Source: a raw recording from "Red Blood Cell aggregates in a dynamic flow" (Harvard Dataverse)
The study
The authors developed an automatic method to detect and size red blood cell aggregates in flow. Human cells in their own plasma run through a microchannel, where a second, co-flowing stream entrains and shears the blood layer.

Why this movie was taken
It is one of 30 recordings covering two samples, three hematocrits (5, 10, 15%) and five flow rates, one recording per condition. This one is sample #6, 15% hematocrit, 23 °C, 20 µL/hr, listed shear rate 18.4/s. Transmitted light, 20X, a single panel cropped to the blood layer; entraining fluid above, wall below and right-to-left flow are inferred. Only the processed video exists. The tint is the authors' detection, not a stain: it codes detected size in each frame (blue small, green medium, red large; order inferred, limits unknown). Small black circles appear to mark centroids. Touching or overlapping cells can be tinted as one object, so a colour change need not mean binding or break-up. About 0.54 µm/pixel (inferred); 60 frames, 0.125 s apart, subsampled from 160 frames/s. Cells move more than their own diameter between frames, so individuals may not be trackable. Motionless specks are probably dirt. Time since flow onset is unknown; no stimulus is recorded.

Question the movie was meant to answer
What sizes of red cell aggregates does the method detect at this hematocrit and flow rate, and do they vary over the recording?

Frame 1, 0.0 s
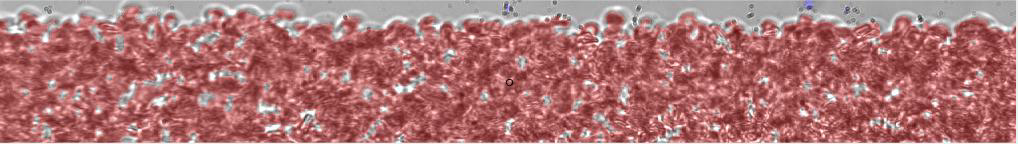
Human red cells are flowing in their own plasma as a crowded layer, sheared by the faster stream alongside. Red cells are flexible biconcave discs about 8 µm wide. From other work, plasma proteins, chiefly fibrinogen, draw them face to face into rouleaux, by bridging or depletion. The attraction is weak and reversible: slow flow brings cells together and lets stacks grow, while stronger shear pulls them apart, so aggregate size reflects a balance that helps make blood thicker at low shear. The recording probes that balance at 15% hematocrit and a listed 18.4/s, a shear at which partial aggregation would be expected.

Here the cells already form a nearly continuous network, broken only by small plasma gaps, and fine parallel striations in the close-up are probably stacked discs seen edge-on. Rounded cells or small clusters bulge into the entraining fluid, giving the layer a scalloped border with few cells beyond it. The detector puts almost the whole layer in the presumed large class, with one centroid near its middle, so it has probably merged it into a single object. Because cells overlap through the channel depth, that shows crowding, not one bound aggregate. The small objects detected in the entraining fluid may be debris. One frame cannot show whether stacks are growing or breaking.

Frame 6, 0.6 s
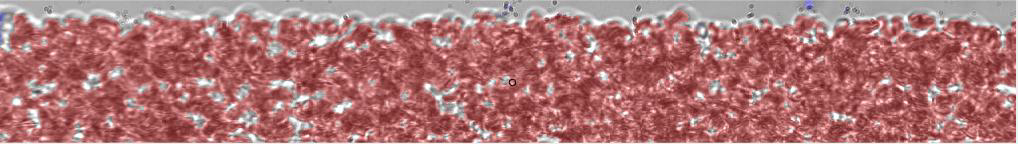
The flow is carrying the crowded layer downstream and shearing it, replacing cells in view rather than visibly building or breaking stacks. Cells just beneath the entrained edge advance about a sixth of the field per frame (roughly 0.7 mm/s at the inferred scale), those at mid-depth about a ninth (0.5 mm/s), and those nearest the wall in view about a sixteenth (under 0.3 mm/s). Neighbouring rows therefore slide past one another at roughly 8/s, gentler than the listed 18.4/s, because the faster stream drags the blood from its free edge. One prominent bulge at that edge, a cell or small cluster, can be matched at only about an eighth of the field per frame. If that match is right, it probably rides near the channel floor or roof, where flow is slower; a faster match is also possible.

The layer remains one presumed large object, so its size class cannot reveal a changing aggregation balance. Brief small-class detections at the border are probably cells momentarily separated by a plasma rim in the segmentation, not released aggregates. The specks in the entraining fluid stay put despite the flow, strengthening the debris reading.

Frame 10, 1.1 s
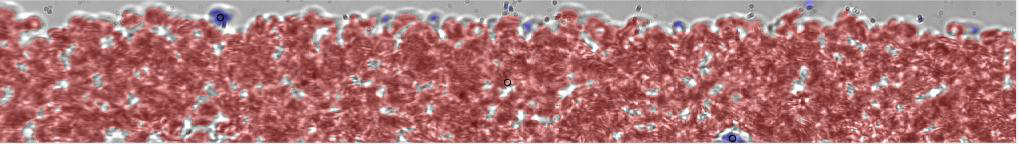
The red cells still flow as one crowded, sheared layer, with no lasting sign that stacks are growing or breaking. Another border bulge can be matched downstream at about an eighth of the field per frame for half a second, close to the earlier bulge's speed. Most of the edge moves faster, nearer a sixth, so this cell or cluster may also lie out of the mid-plane. Cells nearest the wall in view still advance less than half as far as those at the edge, so stacks across the layer keep sliding past each other.

Inside the layer, several plasma gaps are long and oblique rather than round. They may be places where shear is parting neighbouring stacks, or simply packing flaws and depth overlap.

More border cells now fall into the presumed small class, one with its own centroid beside a wide plasma rim. Comparable detections at 0.8 s had gone by 0.9 s, so this probably reflects gaps at an uneven edge rather than disaggregation. The small object on the wall side is cut off by the margin of the view, so it is probably part of the crowd separated from the rest by a plasma gap and the cropping, not a free cell. The rest still merges into one object, which hides the true aggregate sizes.

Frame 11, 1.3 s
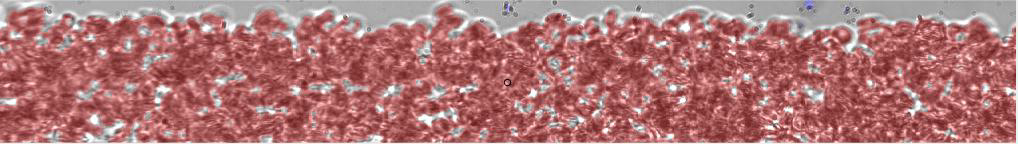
The layer is still being carried past without any sign of rouleaux growing or breaking, and its border cells are again counted as part of one presumed large object. The small-class border detections of the previous frame have all gone within one interval. This supports reading them as cells briefly isolated by a plasma rim in the segmentation, since fresh binding all along the edge at once is unlikely. The separate object at the wall-side margin is no longer detected either; because the view cuts it off, it may simply have left or rejoined the tinted crowd.

A tall border bulge moved downstream by about the same step as earlier ones. Plasma gaps deeper in the layer do not keep up with the edge: around mid-depth they advance about an eighth of the field per frame and near the lower margin about a fifteenth, against more than a sixth for most edge detail. Stacks inside the layer are therefore being sheared, at roughly 8/s. That is gentler than the listed value but enough to keep neighbouring stacks sliding past one another.

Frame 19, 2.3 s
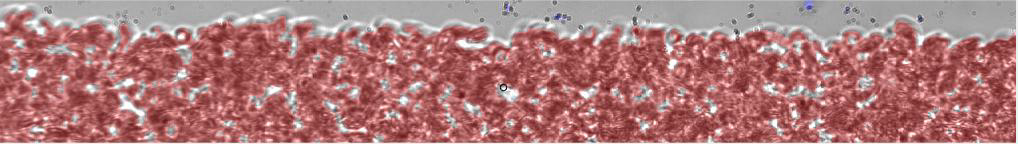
The layer has begun to thin and keeps shearing. Its free edge withdraws toward the wall by about 5 µm between 1.3 and 2.3 s, roughly a twelfth of the visible layer, and it drops first at the upstream end. The change is therefore probably carried in by a shifting balance between the two streams rather than by cells leaving here. Most edge cells advance nearly a fifth of the field per frame (0.8 mm/s), mid-depth cells about an eighth, and the lowest ones about a seventeenth, so neighbouring stacks slide past one another at about 9-10/s.

A large plasma gap well below the border can probably be followed from 1.8 to 2.3 s, changing outline as its neighbours rearrange. A tall border bulge matched over the same time moves hardly faster than this gap, yet most of the edge does. That bulge probably rides in slower fluid near the channel floor or roof.

The tall bulge seen at 1.3 s probably became a separate small-class object by 1.4 s, was tinted with the layer at 1.5 s, and appears separate again farther downstream at 1.6 s, with a pale rim beneath it. This cell or cluster may be loosely held, but release is not shown. Other small-class detections vanish, and the layer again merges into one presumed large object.

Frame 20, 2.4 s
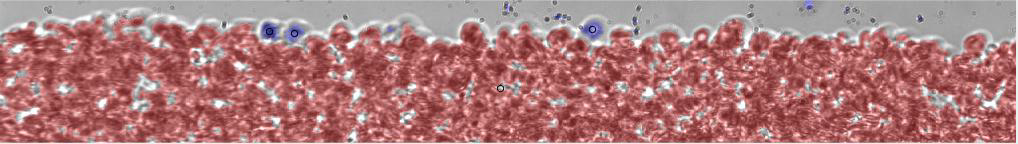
The flow carries the sheared layer on by about one more step without visibly building or breaking rouleaux. A wide plasma gap deep in the layer has probably moved about an eighth of the field, as expected for its depth, while most of the edge moves nearly a fifth. The gap's outline has changed, so cells around it are probably rearranging as they slide.

The edge cells are what differ. Three small-class objects with their own centroids now sit at the border, each about the size of one or two red cells, where the previous frame counted all border cells with the layer. Neighbouring cells that bulge just as far remain in the presumed large class, so a thin plasma rim probably decides the label more than bond strength does. Edge cells have fewer neighbours to adhere to and face the faster stream, so some may be loosely held, but none is seen leaving. The interior still merges into one object, leaving its true aggregate sizes unresolved.

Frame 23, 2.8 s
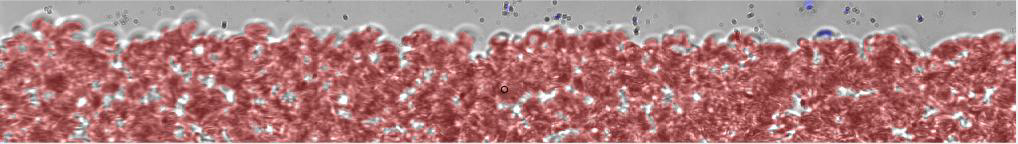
The layer keeps streaming without visible growth or break-up of rouleaux, and its in-focus edge clearly outruns its interior. Two tall border bulges and the notch beside one of them can be followed for several frames, each advancing nearly a fifth of the field per frame, or roughly 0.8 mm/s. This matches most of the edge and exceeds the eighth measured for some earlier bulges, which may have lain in slower fluid nearer the floor or roof. Mid-depth cells advance only about a seventh and the lowest in view about a fifteenth, so stacks across the layer slide at about 10/s. Meanwhile the edge has drawn a few micrometres closer to the wall, and the visible layer is now about an eighth thinner than at the start.

The most upstream small-class object at 2.4 s probably becomes one of these bulges, counted with the layer by 2.5 s. It stays at the border as it travels, so that cell or cluster had not been released. Plasma gaps near the wall still differ in shape, some stretched along the flow; these probably arrived with new cells rather than opening here.

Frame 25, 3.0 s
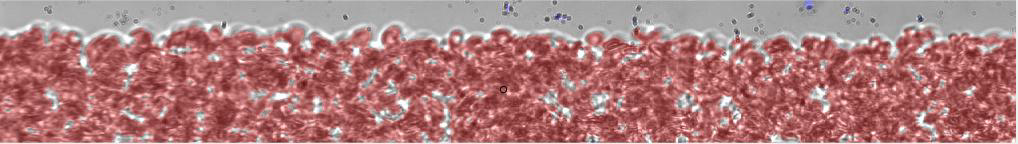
The edge cells still ride downstream with the crowded layer, and I see no sign that rouleaux are growing or breaking. The small-class border cell of 2.8 s probably becomes a bulge counted with the layer at 2.9 s and again at 3.0 s, moving about a fifth of the field per frame. If that match is right, this cell or cluster was not stripped away; only its segmentation changed. Another small-class object appears in a border notch at 2.9 s, with no small-class border object left at 3.0 s.

Several border cells show rounded outlines with pale centres, probably single discs seen partly face-on, while fine striations inside the layer still suggest stacked cells. The long plasma gap in the interior did not close: each step carries cells well beyond that region, so new cells replaced it. Single gaps are hard to follow, but together they advance about a seventh of the field at mid-depth and less toward the wall, so the layer stays sheared while true aggregate sizes remain hidden.

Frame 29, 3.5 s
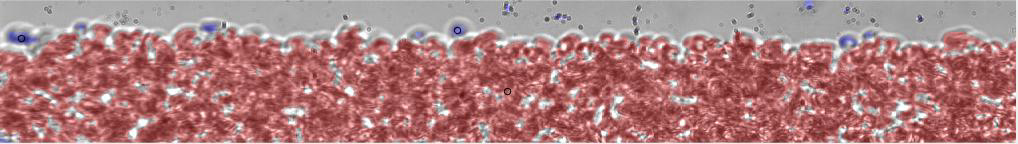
The edge cells look as if they suddenly loosen, but this is probably a change of labelling, while the interior shows no clear growth or break-up of rouleaux. No border cell is counted separately at 3.0 or 3.1 s, two are at 3.3 s, and about seven are at both 3.4 and 3.5 s. Most are about one or two cells wide and still lie against the layer. The jump from two to seven happens in one step all along the edge, whereas the flow replaces only about a fifth of the edge in that time, so a looser stretch cannot simply have been carried in. Several neighbours are blurred and untinted, probably cells lying at another depth, so focus as well as a plasma rim may set the label, and the method can miss edge cells.

A narrow cleft running inward from the edge at 3.1 s, and a notch joined to an oblique gap at 3.3 s, suggest that plasma partly separates neighbouring groups of cells, but I cannot follow either to see it open or close. Most edge detail still advances nearly a fifth of the field per frame. The layer has drawn back to about five-sixths of its starting visible thickness, so the balance between the two streams is still shifting.

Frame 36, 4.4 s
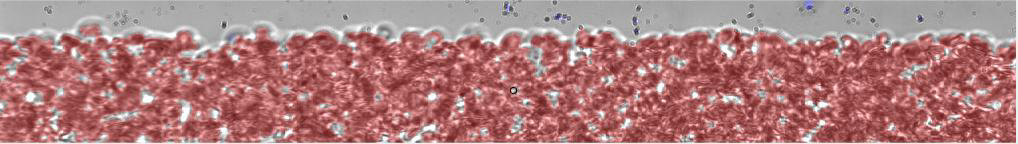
The red cells flow on as one crowded, sheared layer, and its thickness and speed hold nearly level over this interval. About seven border cells or small clusters were counted separately at 3.5 s, but none is at 3.6 or 3.8 s. One step carries only about a fifth of the edge out of view, so most were relabelled while still present, through a changing plasma rim or focus rather than renewed binding. A two-cell-sized border object at 4.0 s is just as brief, and so is another at the wall-side margin at 4.1 s, which the view cuts off.

A cleft between edge cells probably persists from 3.5 to 3.8 s, and a similar one from 4.1 to 4.4 s, each advancing about a sixth of the field per frame (roughly 0.7 mm/s), as expected just beneath the faster edge. Plasma can thus separate neighbouring groups without either visibly detaching. One blurred edge cell seems to lag, perhaps in slower flow at another depth. The interior still merges into one object, leaving true rouleau sizes unresolved.

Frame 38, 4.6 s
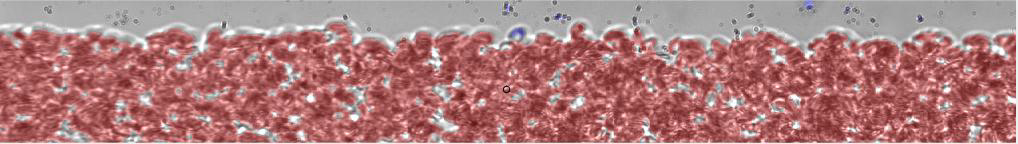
The red cells stream on without visible growth or break-up of rouleaux, and shear spans the whole layer. A tall border bulge advances nearly a fifth of the field in each of two steps (about 0.8 mm/s), matching the edge speed at 2.8 s. Plasma gaps around mid-depth advance about an eighth to a seventh, and those lowest in view only about a fifteenth. Neighbouring stacks therefore slide past one another at about 10/s, as they have since the start, rather than travelling as a plug. This is a shear at which other work finds aggregates of these cells still large but smaller than in slower flow [PMC6053157].

A deep cleft between edge cells at 4.5 s probably reappears downstream as an oblique notch, its outer part wider; sliding or rearranging neighbours could do this. A ring-shaped border cell counted with the layer probably becomes the lone small-class object, while another small-class object is probably relabelled with the layer. Neither is seen released. The merged interior still hides true aggregate sizes.

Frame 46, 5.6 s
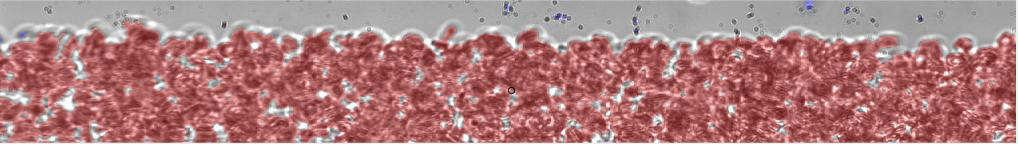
The flow is shearing the red cell layer, with deeper cells lagging those at the edge, and the whole layer is now speeding up: at mid-depth cells move about a tenth faster than at 4.4 s. Two branched plasma gaps in the interior can probably be followed, one from 5.0 to 5.6 s and the other from 5.0 to 5.3 s, at about an eighth of the field per recording interval (near 0.55 mm/s). Border bulges move at nearly a fifth. That gives roughly 10/s between them, the same order as the listed shear. The longer-tracked gap keeps its identity but changes outline, so neighbouring stacks probably slide and rearrange without closing it.

From 5.4 s the pale rim of an object, probably a blurred free cell cut off by the upper margin, travels through the entraining fluid. It enters from upstream already apart from the layer, so its release is not seen. It moves at about 0.65-0.7 mm/s, slower than the layer's edge, and therefore probably drifts near the channel floor or roof.

A tall small-class border cell at 5.5 s is probably the bulge counted with the layer at 5.6 s, so relabelled, not visibly released. The merged interior still hides rouleau sizes.

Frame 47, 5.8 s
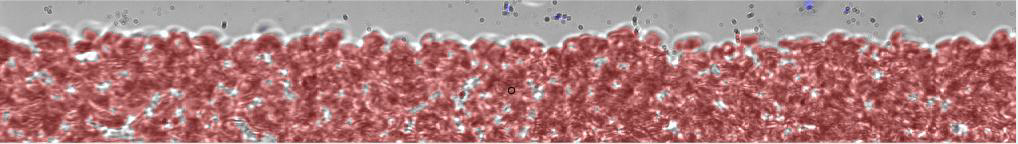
The red cell layer is still being sheared, and this single step shows no visible growth or break-up of rouleaux. A border bulge and a flattened edge cell or cluster farther upstream each advance nearly a fifth of the field, repeating the faster edge speed. An oblique chain of plasma gaps in the interior probably advances only about a seventh to a sixth, keeping its tilt but changing outline. If that match holds, deeper cells again lag the edge while neighbouring stacks rearrange locally. It is less certain whether the long gap near the wall arrived already open or was stretched here.

The gaps in the close-up did not simply close, because one step carries cells past a region that small. No border cell is now in the small class. The one seen at the downstream end has probably left view, while the blurred, untinted edge bulge is probably the tall one counted with the layer at 5.6 s. That again suggests focus or segmentation changed its label, not release.

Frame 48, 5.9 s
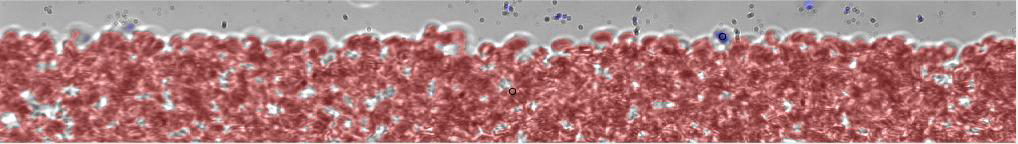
The flow carries the red cell layer on, with its edge still ahead of the interior and no visible growth or break-up of rouleaux. A tall border bulge advances nearly a fifth of the field, while a flattened edge cell or cluster upstream moves nearer a sixth, so edge cells probably do not all travel at one speed. A large plasma gap near the wall may have moved only about a ninth; its outline changed, but that step fits the slower flow at its depth.

In the entraining fluid, the blurred object seen since 5.4 s, probably a free cell, has drifted on by about a sixth of the field, slower than most of the edge despite lying beyond it. A cell near the floor or roof would lag in this way, which may also explain the uneven speeds along the border.

The close-up's oblique gap chain gives way to densely packed, partly striated cells. A similarly gap-poor stretch lay about an eighth to a seventh of the field upstream, so crowding here was probably carried in rather than formed by new binding.

One rounded border cell or small cluster is now small-class. It probably matches a bulge counted with the layer before, so relabelling again seems likelier than release. Another small-class patch overlaps stationary specks and does not show a freed cell.

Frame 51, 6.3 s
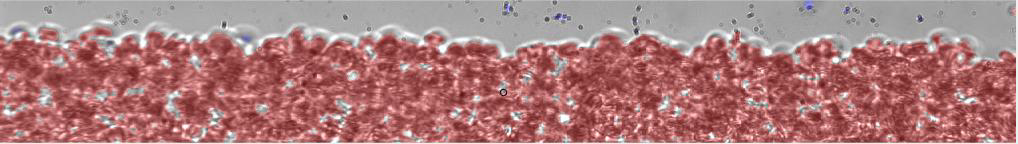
The flow keeps shearing the red cell layer, whose edge is withdrawing toward the wall again after a steadier spell. Its edge cells move together without visible release. From 6.0 to 6.1 s, a small-class border cell or small cluster probably keeps its label while advancing nearly a fifth of the field (about 0.8 mm/s). The bulges just upstream advance about as far and keep their spacing, so the separately counted object is not seen pulling away from its neighbours before it leaves view. Another small-class border object at 6.0 s probably becomes a bulge counted with the layer at 6.1 s, again a relabelling.

The blurred object in the entraining fluid, probably a free cell, leaves downstream after 6.1 s, and a second small, blurred one enters from upstream at 6.3 s. Neither is seen coming off the layer.

A cluster of plasma gaps just beneath the edge probably moves about a sixth of the field from 5.9 to 6.0 s, and a deeper gap only about a seventh in the next step. These fit a speed that falls gradually with depth, so stacks slide past one another across the layer. Gap outlines change too much to tell bond breakage from rearrangement or depth overlap, and the merged interior still hides rouleau sizes.

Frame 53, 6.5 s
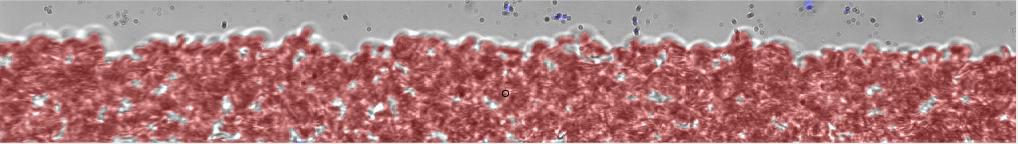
The red cell layer keeps shearing and thinning as it flows, its upstream part now clearly thinner than its downstream part. The clearest case of a separately counted edge cell again ends without visible release. At 6.4 s a rounded border cell or small cluster has its own centroid and a wide plasma rim, just upstream of a tall bulge and the cleft beneath it. Bulge and cleft advance together by about a sixth of the field, and at 6.5 s the likely matching cell is counted with the layer. Even a broad plasma rim therefore need not mean a freed cell. The other small-class border objects also disappear.

Most edge detail advances about a fifth over the same step, so this group may lie in slower fluid at another depth, or the match is wrong. Mid-depth gaps advance about a sixth and lower ones less. In the entraining fluid a small blurred object, a free cell or debris, crosses more than a quarter of the field in one step (about 1.2 mm/s). This confirms that the co-flowing stream outruns the layer it drags.

Upstream-carried cells replace those in the close-up; their fine streaks along the flow may be discs edge-on or motion smear, so they do not establish rouleau orientation.

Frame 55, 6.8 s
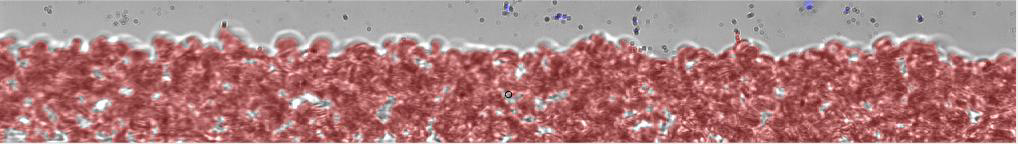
The red cell layer keeps shearing while it thins and speeds up. Its edge now advances more than a fifth, nearly a quarter, of the field per frame (about 1 mm/s), faster than the 0.8 mm/s seen earlier. From 6.6 to 6.8 s several plasma gaps, including a neighbouring oblique pair and a branched gap near the wall, probably advance together by about a seventh of the field (near 0.6 mm/s), roughly keeping their spacing while changing outline. Cell groups around them therefore seem to travel together while rearranging locally, and stacks deeper down lag the border. The shear across the layer has risen to roughly 12-14/s, which should oppose rouleaux more strongly, though no break-up is visible. More gaps in the close-up were probably carried in from upstream rather than opened by rouleaux breaking.

No border cell is separately counted by the end. One immobile speck at the edge makes the labelling problem plain: merged with the layer at 6.5 s, small-class at 6.6 s, merged again at 6.8 s as cells pass it. Overlap in projection alone can thus mimic joining and release, and such specks exaggerate the height of some bulges. True rouleau sizes stay hidden.

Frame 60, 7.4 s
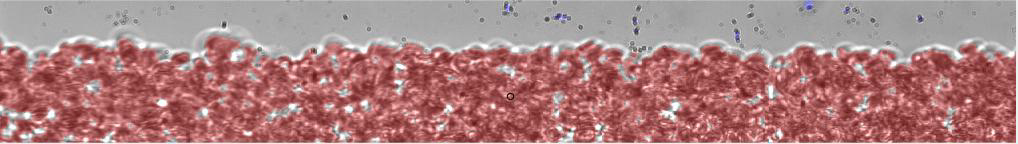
The red cell layer is at its thinnest and its interior at its fastest, with no visible growth or break-up of rouleaux. Its visible thickness has fallen by about a quarter since the start, from roughly 66 to 50 µm, while cells at a given distance from the wall now move nearly half as fast again. Blood passing through the view has therefore changed little, so the co-flow probably drags a thinner layer faster rather than losing its blood supply.

A hooked plasma gap near the wall, curving around a cell or small cluster, can probably be followed from 7.0 s until it reaches the downstream end at 7.4 s. It advances about a seventh of the field per frame (near 0.6 mm/s). It widens into an arch and then looks fragmented, so neighbouring stacks probably rearrange around the plasma pocket; depth overlap could look similar.

Two edge bulges with a blurred cell between them advance together by nearly a fifth at 7.1 s. Later matches are ambiguous, so edge speed may not be uniform. That blurred cell, and another downstream, are untinted at 7.0 s but small-class at 7.1 s. The detector probably missed existing edge cells; it does not show new release. By 7.4 s no border cell is counted separately, and rouleau sizes remain hidden.

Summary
Human red cells in plasma can stack reversibly into rouleaux; other work shows that plasma proteins favour stacking and shear opposes it. From 0.0 to 7.4 s the cells streamed as one crowded, plasma-pocketed layer, dragged by the faster co-flow. I saw no rouleau clearly form or break. Edge cells bulged into the entraining fluid but were not seen to leave. One blurred object, probably a free cell, crossed that fluid at 5.4–6.1 s and a smaller one, a cell or debris, at 6.3–6.6 s, both entering from upstream already apart from the layer.

The layer was sheared throughout. Speed fell smoothly from the edge to the lowest cells in view: about 0.7 to under 0.3 mm/s at first, and about 1 to 0.4 mm/s by 6.8 s. Cell groups therefore slide past one another, and plasma gaps change outline as neighbours rearrange. Some tall or blurred edge cells lagged, probably near the floor or roof of the channel.

The flow was not steady. The visible layer thinned by about a quarter (roughly 66 to 50 µm), mainly at 1.3–3.5 and 5.8–7.4 s, thinning first upstream. Cells at a given distance from the wall sped up by nearly half, and shear across the layer rose from about 8 to 12–14/s, below the listed 18.4/s.

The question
The movie answers the question only partly. The method assigns nearly the whole layer to one presumed large object throughout. Small-class border objects, about one or two cells wide, come and go: none at 3.0 s, about seven at 3.4–3.5 s, none at 3.6 s, one at 5.9 s. No medium-class object was detected. In the 10% hematocrit recording at 35 µL/hr, where cells are sparser, all three classes appear, so crowding probably limits the method here. A study by the same group likewise found no clear trend at 15% at body temperature, because separate aggregates were hard to distinguish [PMC6053157].

Reported counts therefore vary, but true aggregate sizes and their variation stay unresolved. Focus, plasma rims and immobile specks change labels (6.5–6.8 s). The large object also shrinks as the layer thins, which need not mean disaggregation.

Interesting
1. The layer thins while speeding up. Immobile specks rule out camera drift. Thickness times speed changes only by about a tenth, so a faster co-flow explains this better than a falling blood supply; a pump still settling is a guess. The 15%, 35 µL/hr recording also moves slower when thicker, and the 10%, 7.5 µL/hr one is nearly steady in speed. I am confident of both trends, unsure of cause. Record longer, monitor both flow rates, and relate aggregate size to shear measured at each moment.

2. Edge cells stay with the layer despite facing the faster stream. Adhesion could hold them, but laminar flow with little mixing would look the same. I am confident that no release was seen in view, and unsure why. Compare plasma with a non-aggregating buffer at matched viscosity and flow, then add fibrinogen.

3. Some plasma pockets persist while changing shape, such as the branched gap at 5.0–5.6 s and the hooked gap at 7.0–7.4 s. They may mark boundaries where cell groups slide, making shear uneven between groups; depth overlap is an alternative. My confidence is low to moderate. Image a thin optical section at 160 frames/s or faster, with sparsely labelled cells, and compare gap lifetimes with and without aggregation.

